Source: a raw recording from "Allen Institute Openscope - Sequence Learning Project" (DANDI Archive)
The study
Head-fixed mice on a running wheel passively watch three 2 s natural movie clips (A, B, C: greyscale close-ups of mice and their surroundings) while two-photon imaging covers four visual areas at two depths each. Random-order sessions come before and after training on the fixed sequence A-B-C, to ask whether cortical neurons come to predict a learned sequence.

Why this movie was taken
One of many recordings, not chosen for what it shows. Awake male mouse 686381 (Cux2-CreERT2;Camk2a-tTA;Ai93, GCaMP6f in upper-layer excitatory neurons), no earlier training on record, 50 min into a random-order session; primary visual cortex, 183 µm deep. Left: fluorescence, brighter when a cell fires. Right: dF/F against each pixel's median in this clip, black 0% to white +36%, so steady brightness does not show; flickering speckle is noise. 142 frames over 59.32 s, about 0.42 s apart, each averaging 4 raw frames; brief events are blurred. Pixels 1.2 µm. Motion-corrected, cropped, shrunk and smoothed. Onsets (s): grey 0.8, B 2.8, grey 4.8, B 6.8, grey 8.8, B 10.8, C 12.8, B 14.8, A 16.8, grey 18.8, C 20.8, with changes continuing every 2 s. Running is recorded at 17-26 cm/s until about 9 s, then about 1, then 0 from 12 s.

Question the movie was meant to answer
Which cells change in fluorescence, when, and is there any relation to clips, grey screen or running?

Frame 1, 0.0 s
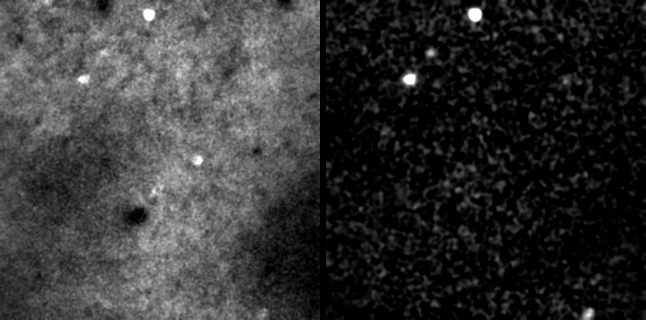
The tissue is layer 2/3 of primary visual cortex, where excitatory neurons carry GCaMP6f, a calcium sensor that brightens when spikes open voltage-gated calcium channels. The diffuse glow is mostly neuropil, the mesh of labelled dendrites and axons. Small dark holes are probably blood vessels running through the plane, and the broad dim areas are probably shadows of vessels nearer the surface. In other V1 recordings, these neurons combine thalamic input with local and feedback signals, firing sparsely to preferred image features, and running often raises their gain. Because the clips come in random order and no training is on record, this session can show responses to clips, grey or running, but not a learned A-B-C expectation.

Right now the mouse is running, clip C is about 1.2 s old, and only a few cells are active. Two compact somata near the top of the field are far above their own medians, with a weaker one between them and another at the bottom edge. A bright soma near the centre has no dF/F signal, so it sits near its usual level, from steady activity or high resting fluorescence. The rest of the field shows only noise, so its neurons are silent or too weakly active to detect. GCaMP6f decays over hundreds of milliseconds, so the active cells may have started firing before this clip began, and one frame cannot tie them to stimulus or running.

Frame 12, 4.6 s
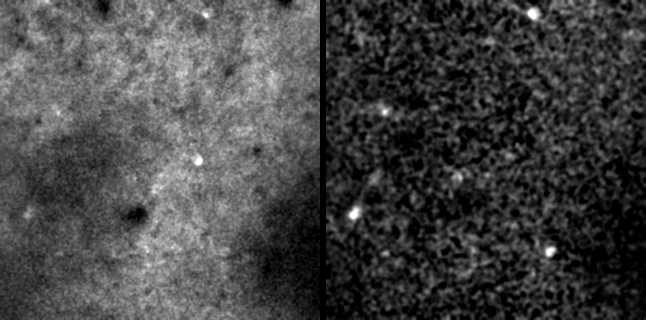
V1's active set is turning over rapidly, with small groups of neurons firing briefly while most stay quiet. As C reaches its last images at 0.4 s, three new somata join the first two: one near the top centre and two on the upper right. All are fading or gone by 0.8 s, too early for the grey onset to explain their decline. Firing does not stop in grey: a top neuron and two weaker upper-left ones are active at 1.3 s, the top one still at 1.7 s, and another upper-left neuron flares at 2.5 s. That last cell is already fading at 2.9 s, consistent with a short spike burst followed by GCaMP6f decay.

After B begins, the active group keeps changing: one mid-right soma at 2.9 s, others at the top and right edges at 3.8 s, then at least four by 4.6 s, late in the clip. Different moments of B may drive different cells, but spontaneous firing remains possible; B's return at 6.8 s offers a test. Steady running alone cannot explain the turnover, though it may raise excitability.

At 4.6 s, a faint streak leaving the left-hand soma may be its dendrite. The neuropil also rises diffusely, by about 5%, probably from shared input or arousal, as no comparable change in the tissue's fixed texture accompanies it.

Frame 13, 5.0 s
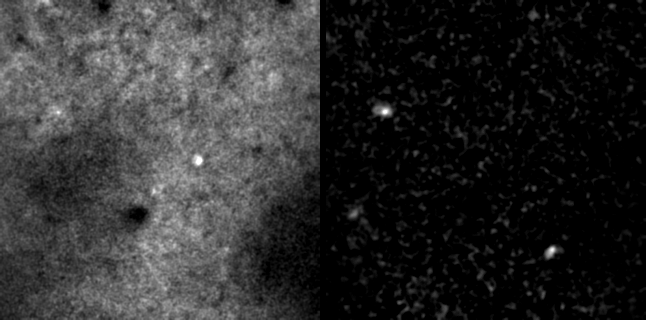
V1's broad activity falls back as the screen turns grey at 4.8 s, leaving only a few neurons elevated. The upper-left soma is brighter and fuller than at 4.6 s, so it probably kept firing across the transition or fired again. The lower-right soma remains high. The top-edge cell has nearly returned to its median, while the left-hand soma is much dimmer and its dendrite-like streak is gone, as expected if their bursts ended and GCaMP6f calcium signals decayed.

The neuropil drops by about 7% across almost the whole field within one frame. Losing B's visual drive could contribute, but the grey has lasted only about 0.2 s, so B's own last images, or a fall in shared or arousal-linked input, may have ended it first. The tissue's fixed texture and the large vessel's size stay within their usual frame-to-frame scatter, so brain movement is not needed. Running stays high, so stopping cannot explain the decline.

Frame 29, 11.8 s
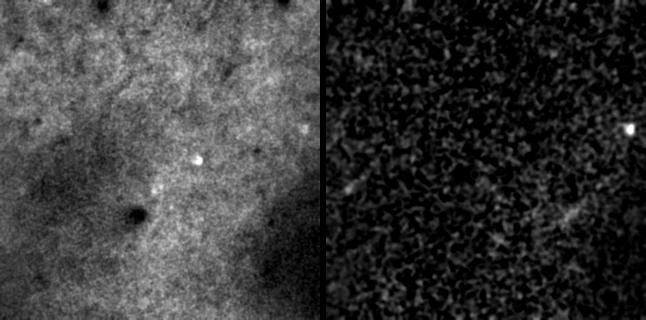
V1 activity over this interval is tied to clip B: neurons fire when it returns, in an order that repeats, and the cortex is nearly silent through most of the grey that follows. The lower-right cell lit at 5.0 s peaks at 5.4 s and is quiet by 6.3 s. In the second B, a mid-right soma and a top-edge soma fire at 7.2 s. A right-edge soma then rises to about 30% above its median at 8.0 s, alongside a stronger left-edge one. A neuron beside the first mid-right cell follows at 8.4 s, and the upper-left and lower-right cells of 4.6 s return as B ends at 8.8 s.

The right-edge neuron also fired about 1 s into the first B, and now fires about 1 s into the third, at 11.8 s. Three matching passes make a preference for that moment of B likely. Its third response comes while the mouse barely moves, so strong running is not needed. From 9.3 to 10.5 s no clear soma response is visible, during grey and the end of running together.

The neuropil rises at 7.2 and again at 11.8 s, favouring shared visual input over movement. Its low level at 8.4 s suggests a drive that varies within B.

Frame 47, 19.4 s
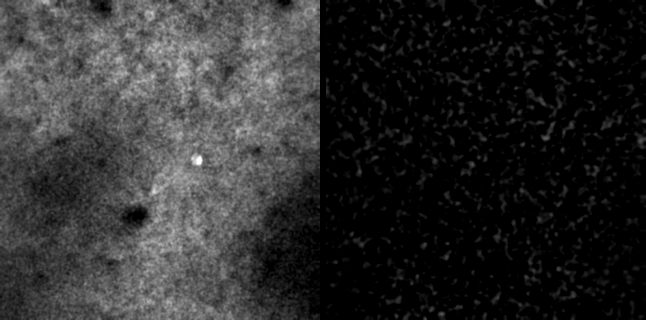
V1 keeps firing sparsely while the mouse is still, and its neurons sort by clip and by moment within a clip. The upper-left neuron linked to B's end is active at 13.0 s, just after B gives way to C, and again at 16.8 s, as B gives way to A. With its firing at 5.0 and 8.8 s, it has marked the end of all four Bs, so its drive probably comes from B's last images, with GCaMP6f decay carrying the signal past the switch.

C's strongest responses come at 13.5 s, 0.7 s into the clip: the two bright somata of 0.0 s, which was also during C, fire together again, one with a dendrite-like streak. The neuropil rises with them. Different foci follow late in C at 14.3 s. The right-edge neuron is weakly active at 16.0 s, 1.2 s into the fourth B, so it keeps its timing with a smaller response.

Two lower-right neurons rise at 16.8 s and stay high at 17.2 s, so they may follow the start of A. At 18.5 s, late in A, three others fire: one at the upper-left edge, a left-hand one below it and one at upper right. After 0.6 s of grey, no soma stands out and the neuropil has sunk widely, most simply because visual drive is lost, though lower arousal could contribute. Stopping cannot explain this late drop.

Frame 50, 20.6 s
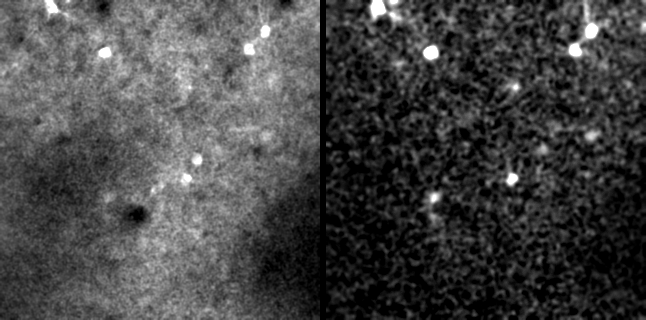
V1 switches abruptly from near-silence to its largest joint burst described so far. No soma stands out through 20.2 s. By 20.6 s, about six neurons are strongly active: one at the upper-left edge, one below it, an adjacent pair at upper right, one beside the steadily bright central soma and one bordering the large vessel. Several weaker foci join them. Such sudden brightening fits near-synchronous spiking and rapid calcium entry. A thin streak leaving one upper-right soma is probably its dendrite.

The neuropil also rises widely, by about 5%, suggesting shared input, and the stable vessel outline makes a focus shift a poor explanation for such localised brightening. The mouse is still, so running is not needed. The frame falls about 0.2 s before C, favouring a spontaneous or arousal-linked burst late in grey, but frame averaging could let C's earliest response contribute if the label marks the frame's start. None of these neurons is the late-B cell or one of the pair that fired in C at 13.5 s. The cell below the upper-left edge lies where a weaker one was active at 0.0 and 1.3 s, so it is probably the same neuron.

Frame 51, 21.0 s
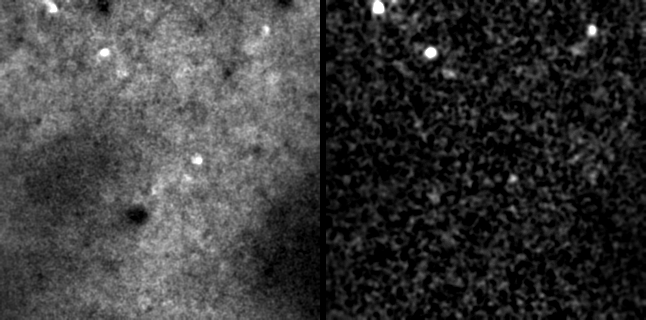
V1's joint burst is collapsing within about 0.4 s, and its cells fade unequally. The two upper-left somata have not fallen at all, at about 50 and 60% above their medians, and one of the upper-right pair stays strongly elevated, probably because they fired more spikes or are still firing. The other upper-right soma and the one beside the steadily bright central cell have dropped to fainter signals, as expected once spiking stops and GCaMP6f releases calcium. Most of the weaker foci and the dendrite-like streak are gone.

C has just begun, yet no strong new soma joins and the neuropil falls by about half from its peak. This favours a burst that began late in grey over a sustained response to C, though a brief onset response remains possible. Only a weak focus appears beside the persistent upper-left cell; it lies away from the focus seen late in C at 14.3 s and is probably a different neuron.

The tissue's fixed texture does not shift between these frames, so the unequal fading probably reflects differences in spiking.

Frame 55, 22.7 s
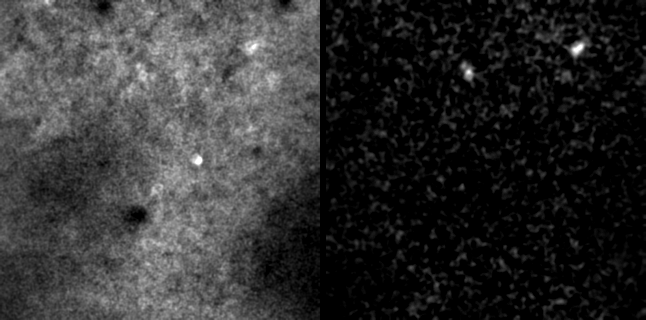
V1 returns to sparse firing during C, with neurons taking turns instead of joining another burst. Both persistent upper-left somata and the remaining bright upper-right one have fallen to under a third of their 21.0 s signals by 21.5 s, so their spiking has probably stopped and GCaMP6f is releasing calcium. A neuron below the upper-left pair rises at 21.5 s, 0.7 s into C, peaks at 21.9 s and is almost gone by 22.3 s. It sits exactly where one of the bright pair fired during C at 0.0 and 13.5 s, so this is its third response to the same part of C. Its partner at the top edge is only weakly active this time.

A top-centre neuron then fires at 22.3 and 22.7 s. It matches the cell active at 0.4 s and a faint focus at 14.3 s, both also late in C. An upper-right soma is strongly active at 22.7 s too. It matches the partner that faded first after the burst, so it probably fired again.

Repeated order across three passes makes it likely that successive images in C drive different cells. The neuropil rises briefly at 22.3 s and is back to its median at 22.7 s, so the last two cells need no large shared surge. The mouse is still, so running is not needed.

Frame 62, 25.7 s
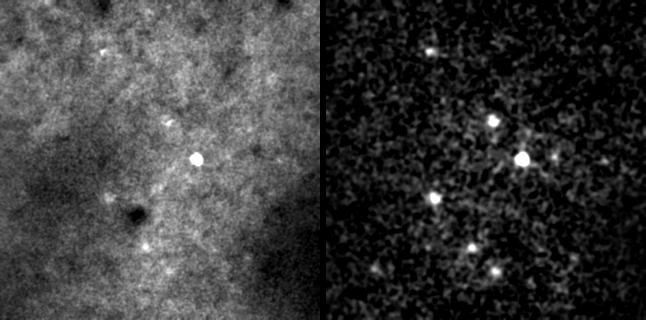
V1 goes from near-silence to a second wide burst, mostly of different neurons from the one at 20.6 s but sharing at least two with it. Both late-C cells have faded by 23.1 s, and until 24.4 s only weaker foci appear. At 24.8 s, as one grey screen follows another, a soma near the vessel and another at upper right fire. Both are down by 25.2 s, when a neuron below the vessel joins in and stays active.

By 25.7 s about six somata are strongly elevated, including the central cell, which now far exceeds its median. Its steady brightness therefore did not mean it was unresponsive: it probably fired a strong burst on top of high resting fluorescence. The soma bordering the vessel and the one below the upper-left edge also fired at 20.6 s, so some neurons are recruited by both events.

The neuropil rises with the somata, suggesting shared input. The screen has been grey since 22.8 s, so no clip image can have driven this burst. Like the earlier one late in grey, it is more likely internally generated, through recurrent, feedback or arousal-linked input. Running stopped long before, so it is not needed.

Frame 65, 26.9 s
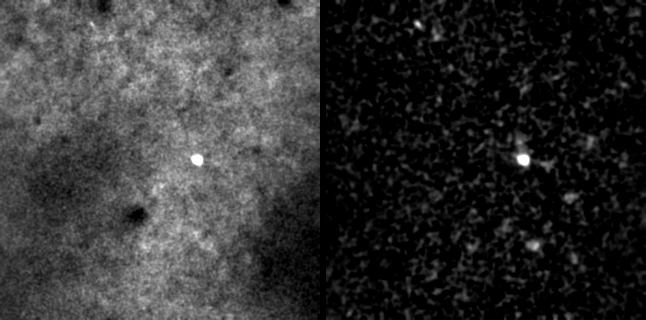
V1's second burst breaks up quickly, with the central neuron carrying on after most partners go quiet. By 26.1 s three of the strongly active somata are nearly back to baseline and the upper-left one is fading. The soma beside the vessel instead rises further, to about 77% above its median, before it dims at 26.5 s, so it probably fired more spikes after its partners stopped. The central cell stays beyond the display's 36% limit from 25.7 to 26.5 s, so its peak cannot be timed. At 26.1 s several short processes light up around it, probably basal dendrites. Backpropagating spikes opening dendritic calcium channels would explain this, making strong spiking the likely source of its rise. The dendrites are lost by 26.5 s, before the soma, as thin processes clear calcium faster; faint stubs return at 26.9 s.

The soma shrinks but stays elevated at 26.9 s, from continued spikes or slow decay in a cell rich in GCaMP6f. An upper neuron is active at 26.1 and 26.5 s, and a top-right one at 26.5 s. The neuropil falls during the same grey screen, so the switch to A at 26.8 s did not end the burst. A lower-right neuron appears at 26.9 s with A's start, at the place where one fired around the previous A onset.

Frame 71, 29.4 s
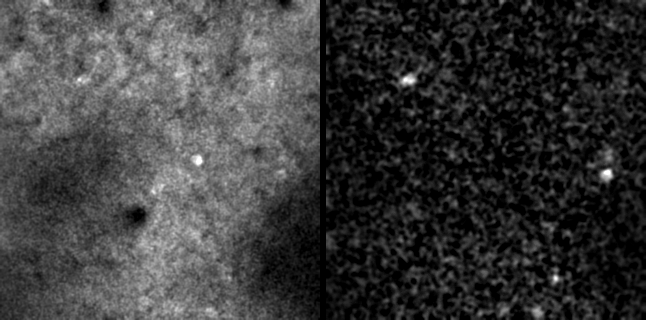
V1 finishes its second burst while A plays, goes almost silent, then begins a sparser round of firing as C returns. The central cell fades steadily from 26.9 s and is near its median by 28.6 s. That smooth decline favours calcium clearance after strong spiking over continued firing; the cell still looks bright in raw fluorescence because its resting level is high. The lower-right neuron that appeared with A peaks at 27.3 s and is quiet by 28.2 s. It was silent in the burst and fired around the earlier A onset, so the first images of A may drive it.

At 28.6 s, late in A, a left-hand soma and a weaker upper-right one light up, then fade by 29.0 s. Both match cells that fired late in A at 18.5 s, so A's last images probably drive them.

After C starts at 28.8 s, the neuropil rises broadly and a bottom-edge cell becomes active. By 29.4 s, 0.6 s into C, an upper-left soma and a right-edge soma are strongly elevated, with a smaller lower-right focus. The upper-left soma is the neuron that fired in C at 0.0, 13.5 and 21.9 s, making a fourth matching pass. The mouse remains still, so this response does not depend on running.

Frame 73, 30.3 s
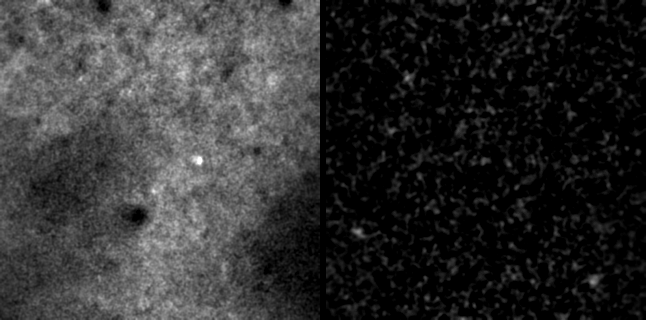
V1's response to C runs down within about a second, and its neurons drop out one after another. The right-edge soma and the lower-right focus are back near the noise by 29.9 s, while the bottom-edge cell leaves at most a trace. The upper-left C neuron instead climbs, from about 28% at 29.4 s to 42% at 29.9 s, so it kept spiking longer, but only a faint signal remains at 30.3 s, as expected once GCaMP6f releases calcium. This peak, about 1.1 s into C, is close to its timing in the previous C.

Two weak foci now appear, at lower left and lower right. The latter lies away from the earlier lower-right focus but matches one at 22.3 s, at a similar late phase of C, so it is probably a later-responding neuron.

The neuropil falls widely by 29.9 s and stays low, all before the change due at 30.8 s. Shared input therefore seems to fade within C, through its changing images or adaptation, while individual neurons still respond in turn. The tissue's fixed texture holds steady, so the right-edge soma's loss probably reflects a short burst ending.

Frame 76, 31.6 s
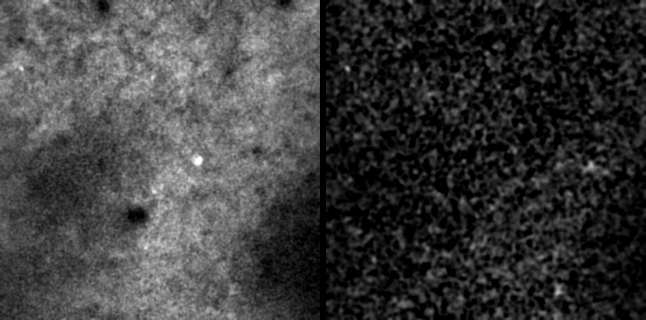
V1 falls nearly silent as C gives way to grey at 30.8 s, then its neuropil rises again with hardly any strong cell firing. The lower-left neuron outlasts the lower-right one: it is still active at 30.7 s and weaker at 31.1 s, as expected when a short burst ends and GCaMP6f releases calcium. At 31.1 s, about 0.3 s into grey, no soma is clearly active and the neuropil is low, so the change itself evokes no visible onset response here.

By 31.6 s the neuropil has risen by about 4%, most clearly across the centre and lower right, with two weak foci at mid-right and near the bottom right. A tiny upper-left point is too small for a soma and may be a bouton or dendrite. Shared input driving many processes weakly would fit. The screen is blank and unchanging by now, so this input is probably internal, such as feedback, recurrent or arousal-linked drive, or a delayed response to C's disappearance. The mouse remains still.

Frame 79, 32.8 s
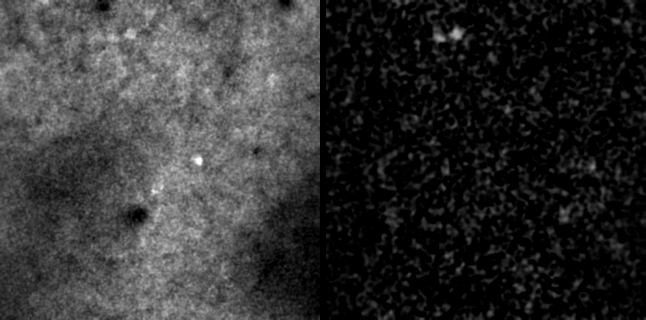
V1's weak rise in input during grey gives way to a few neurons firing in turn, with no wide burst. The mid-right focus was the start of a strong response: that soma peaks at 32.0 s at about 45% above its median, is weak at 32.4 s and leaves only a trace by 32.8 s, consistent with a short spike burst followed by GCaMP6f releasing calcium. Fainter foci at the right edge and lower left accompany its peak but do not last. The lower-left one is the neuron that was active at 30.7 s, probably firing again.

By 32.4 s activity has passed to a soma near the top and a weaker neighbour. At 32.8 s the first is dimming while the neighbour has risen slightly but is still the fainter, so the neighbour probably fired later. Both were active before the change due at 32.8 s, from one grey screen to another, so it did not trigger them.

The neuropil falls as these cells fire, so they need no large shared surge. With a blank screen throughout, this sequence is probably spontaneous: V1 neurons take turns even when no images change. The top neuron lies where a weaker one fired at 24.0 s, also in grey.

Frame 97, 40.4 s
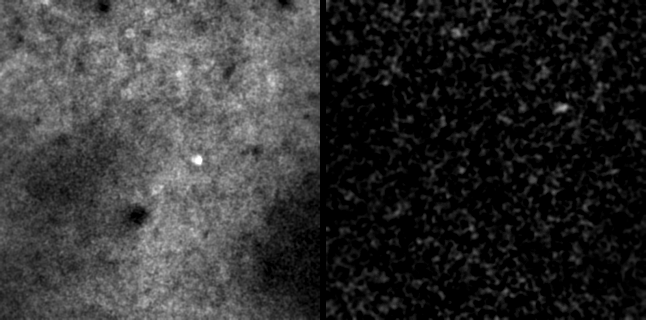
V1 fires sparsely through this interval, mixing a repeated response to C with firing in grey. One left-hand neuron responds strongly twice: it jumps to about 94% above its median at 34.9 s, just as C replaces grey, and fades by 35.8 s, then reaches 84% at 38.7 s and 110% at 39.1 s. The second rise begins late in grey, before the screen changes to another grey, and the cell was silent at the previous C onset, so no onset explains both.

The two C neurons fire together again at 35.8 s, 1.0 s into C, and a third, at upper centre, fires late in C at 36.6 s, where it was active at 0.4 and 22.7 s. C thus calls up the same cells in the same order. A left-edge soma joins at 36.6 s as the neuropil rises modestly.

In grey, about five somata are active together at 38.7 s: two strong left-hand ones, a weaker neighbour and two below the vessel. One of these also fired at 25.7 s. The top neuron of 32.8 s is active at 38.3 s, then strongly at 39.5 and 40.0 s, and is fading at 40.4 s, when an upper-right cell appears. Its activity here is again confined to grey. The still mouse shows that these repeats need no running.

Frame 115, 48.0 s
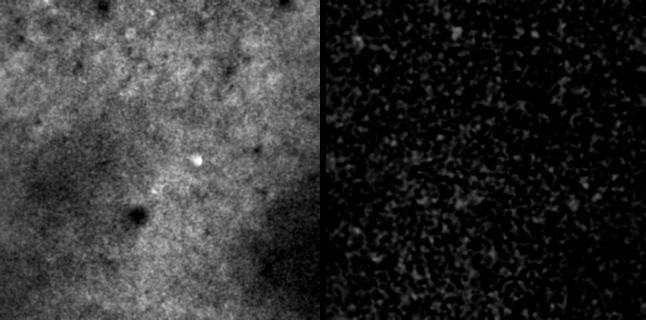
V1 alternates between a sustained response in grey, a brief repeat of the C pair, and a strong single-cell burst. A lower-right soma rises at 40.8 s and holds about 60% above its median until 42.1 s, so it probably kept firing for over a second; it is near baseline by 42.9 s. A mid-right neighbour fires more briefly, starting with it at 40.8 s. The screen stays grey throughout, so no image can be driving them.

C returns at 42.8 s, and by 43.8 s both C neurons are strongly active together, at the same phase as before; both are gone by 44.2 s. A bottom-edge neuron follows at 44.6 and 45.0 s, and no soma stands out at 45.4 s.

At 46.7 s, late in grey, the top neuron seen at 32.4 and 39.5 s fires strongly again, and a lower-left soma joins it with a faint trailing process, probably a dendrite. Both stay high at 47.1 s, just after A begins, when a lower-right neuron that fired early in A at 17.2 s is weakly active too. By 48.0 s only a weak ring remains at the top cell, consistent with GCaMP6f releasing calcium around a dim nucleus. The ring at 40.4 s likewise followed a strong burst. This cell's bursts have all begun in grey, so spontaneous firing or a response to blank screens fits better than any clip.

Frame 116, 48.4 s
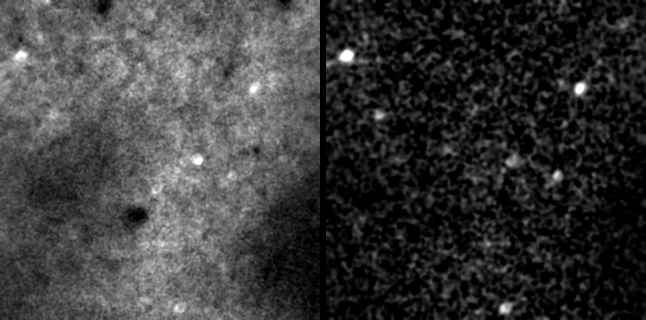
V1 leaves near-silence and recruits a scattered group of neurons within one frame, late in clip A. Somata at the upper-left edge and upper right rise to 40-45% above their medians from little or no signal at 48.0 s, so each probably fired several spikes as calcium entered. Mid-right and bottom-edge somata and a left-hand one respond more weakly, with a faint focus beside the central cell. The top cell's remaining ring is almost lost in the noise.

Activity comes about 1.6 s into A, before the change due at 48.8 s, so that change did not trigger it. The upper-left-edge, left-hand and upper-right cells are the three that fired together at 18.5 s, 1.7 s into an earlier A, and the left-hand and upper-right ones also fired at 28.6 s, 1.8 s into another. The same cells at the same phase of three As make A's last images the likely drive. They are not the cells of the 20.6 s grey burst.

The neuropil rises by about 3%, suggesting shared input. The tissue's fixed texture is steady, and the mouse remains still.

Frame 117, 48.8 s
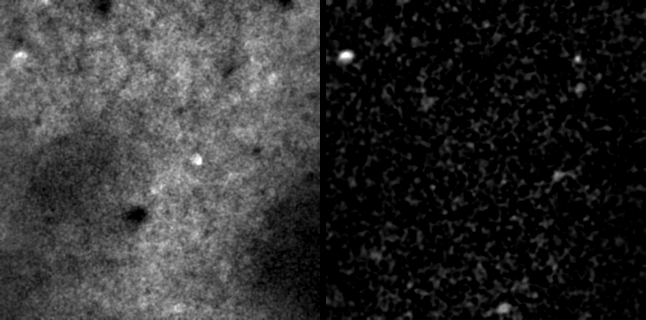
V1's scattered group falls apart within one frame, leaving the upper-left-edge neuron as the only strong survivor. It falls only from about 45 to 35% above its median, so it probably fired more spikes or is still firing. The upper-right soma, nearly as strong at 48.4 s, drops to a faint signal, consistent with a short burst followed by GCaMP6f releasing calcium. The mid-right and bottom-edge cells dim more slowly, and the left-hand soma and the focus beside the central cell are lost in the noise.

A short process now shows beside the fading mid-right soma. It may be a dendrite still clearing calcium, but at this faint level noise cannot be excluded.

The neuropil falls widely, so shared input has probably waned as A ends. The frame falls at the switch from A to C, too early to judge any response to C. The late-A response is therefore brief: most of its cells are active for less than a second, as they were at 18.5 and 28.6 s.

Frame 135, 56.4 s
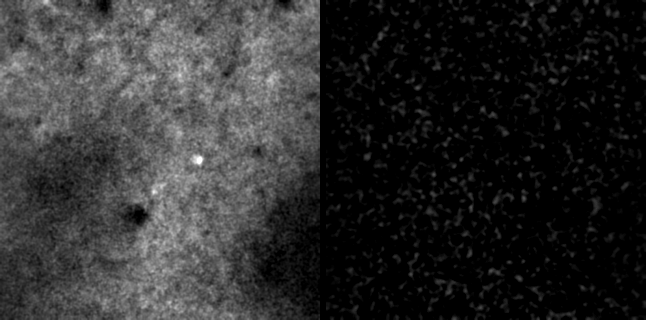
V1 stays in a quiet phase after the scattered group at 48.4 s, yet its clip-linked neurons still respond, only more weakly. The upper-left-edge neuron that outlasted its partners is back in the noise by 49.6 s, so its firing has ended and GCaMP6f has released calcium. The upper-left C neuron rises at 49.6 s, 0.8 s into C, and again at 55.5 s, 0.7 s into the next C, to about 17 and 23% above its median, roughly half its best responses. Its top-edge partner is silent both times. The late-C neuron is faintly active at 50.5 s.

A lower-right soma is weakly elevated at 50.1 s, lost at 51.3 s and weakly elevated again at 52.6 s, perhaps from one or a few spikes each time. At 52.6 s, 1.8 s into A, the upper-right and upper-left-edge cells of the late-A group show faint signals, with another focus near the bottom edge. The response thus keeps its timing while its size falls, through lower excitability, adaptation or arousal. A tiny point beside the central cell at 51.3 s is more likely a bouton or dendrite than a soma.

At 56.4 s C is about 1.6 s old and almost nothing fires. The late-A cells stay silent at this phase of C, so clip identity matters to them as well as time since onset.

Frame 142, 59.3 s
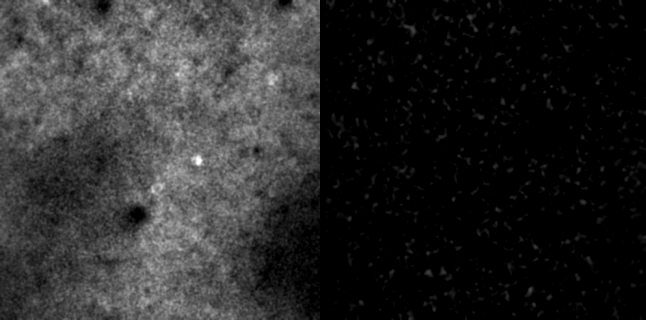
V1 ends the clip nearly silent, after a single right-edge neuron fires strongly and briefly in clip B. No soma is clearly active at 57.2 s, but by 58.1 s this cell is far above its median while the neuropil rises widely, suggesting that weak shared input pushed one neuron well past threshold. It is lost in the noise by 58.5 s, fitting a short burst and rapid GCaMP6f decay.

This is the first B since 14.8 s, and the cell fires about 1.3 s into it, at the same place and nearly the same phase as in the four earlier Bs. It has been silent through every A, C and grey screen between, so B's images from about 1 s onward are its likely drive. Its response is as large as those at 3.8 and 11.8 s, so neither running nor the cortex's recent quiet determines its size.

The neuropil is already lower at 58.5 s, so the change from B to grey at 58.8 s did not start its fall. Just after that change, faint foci at the left and near the centre appear, then vanish by 59.3 s, when neuropil is low too. The upper-left late-B neuron stays silent this time, so its response is less reliable.

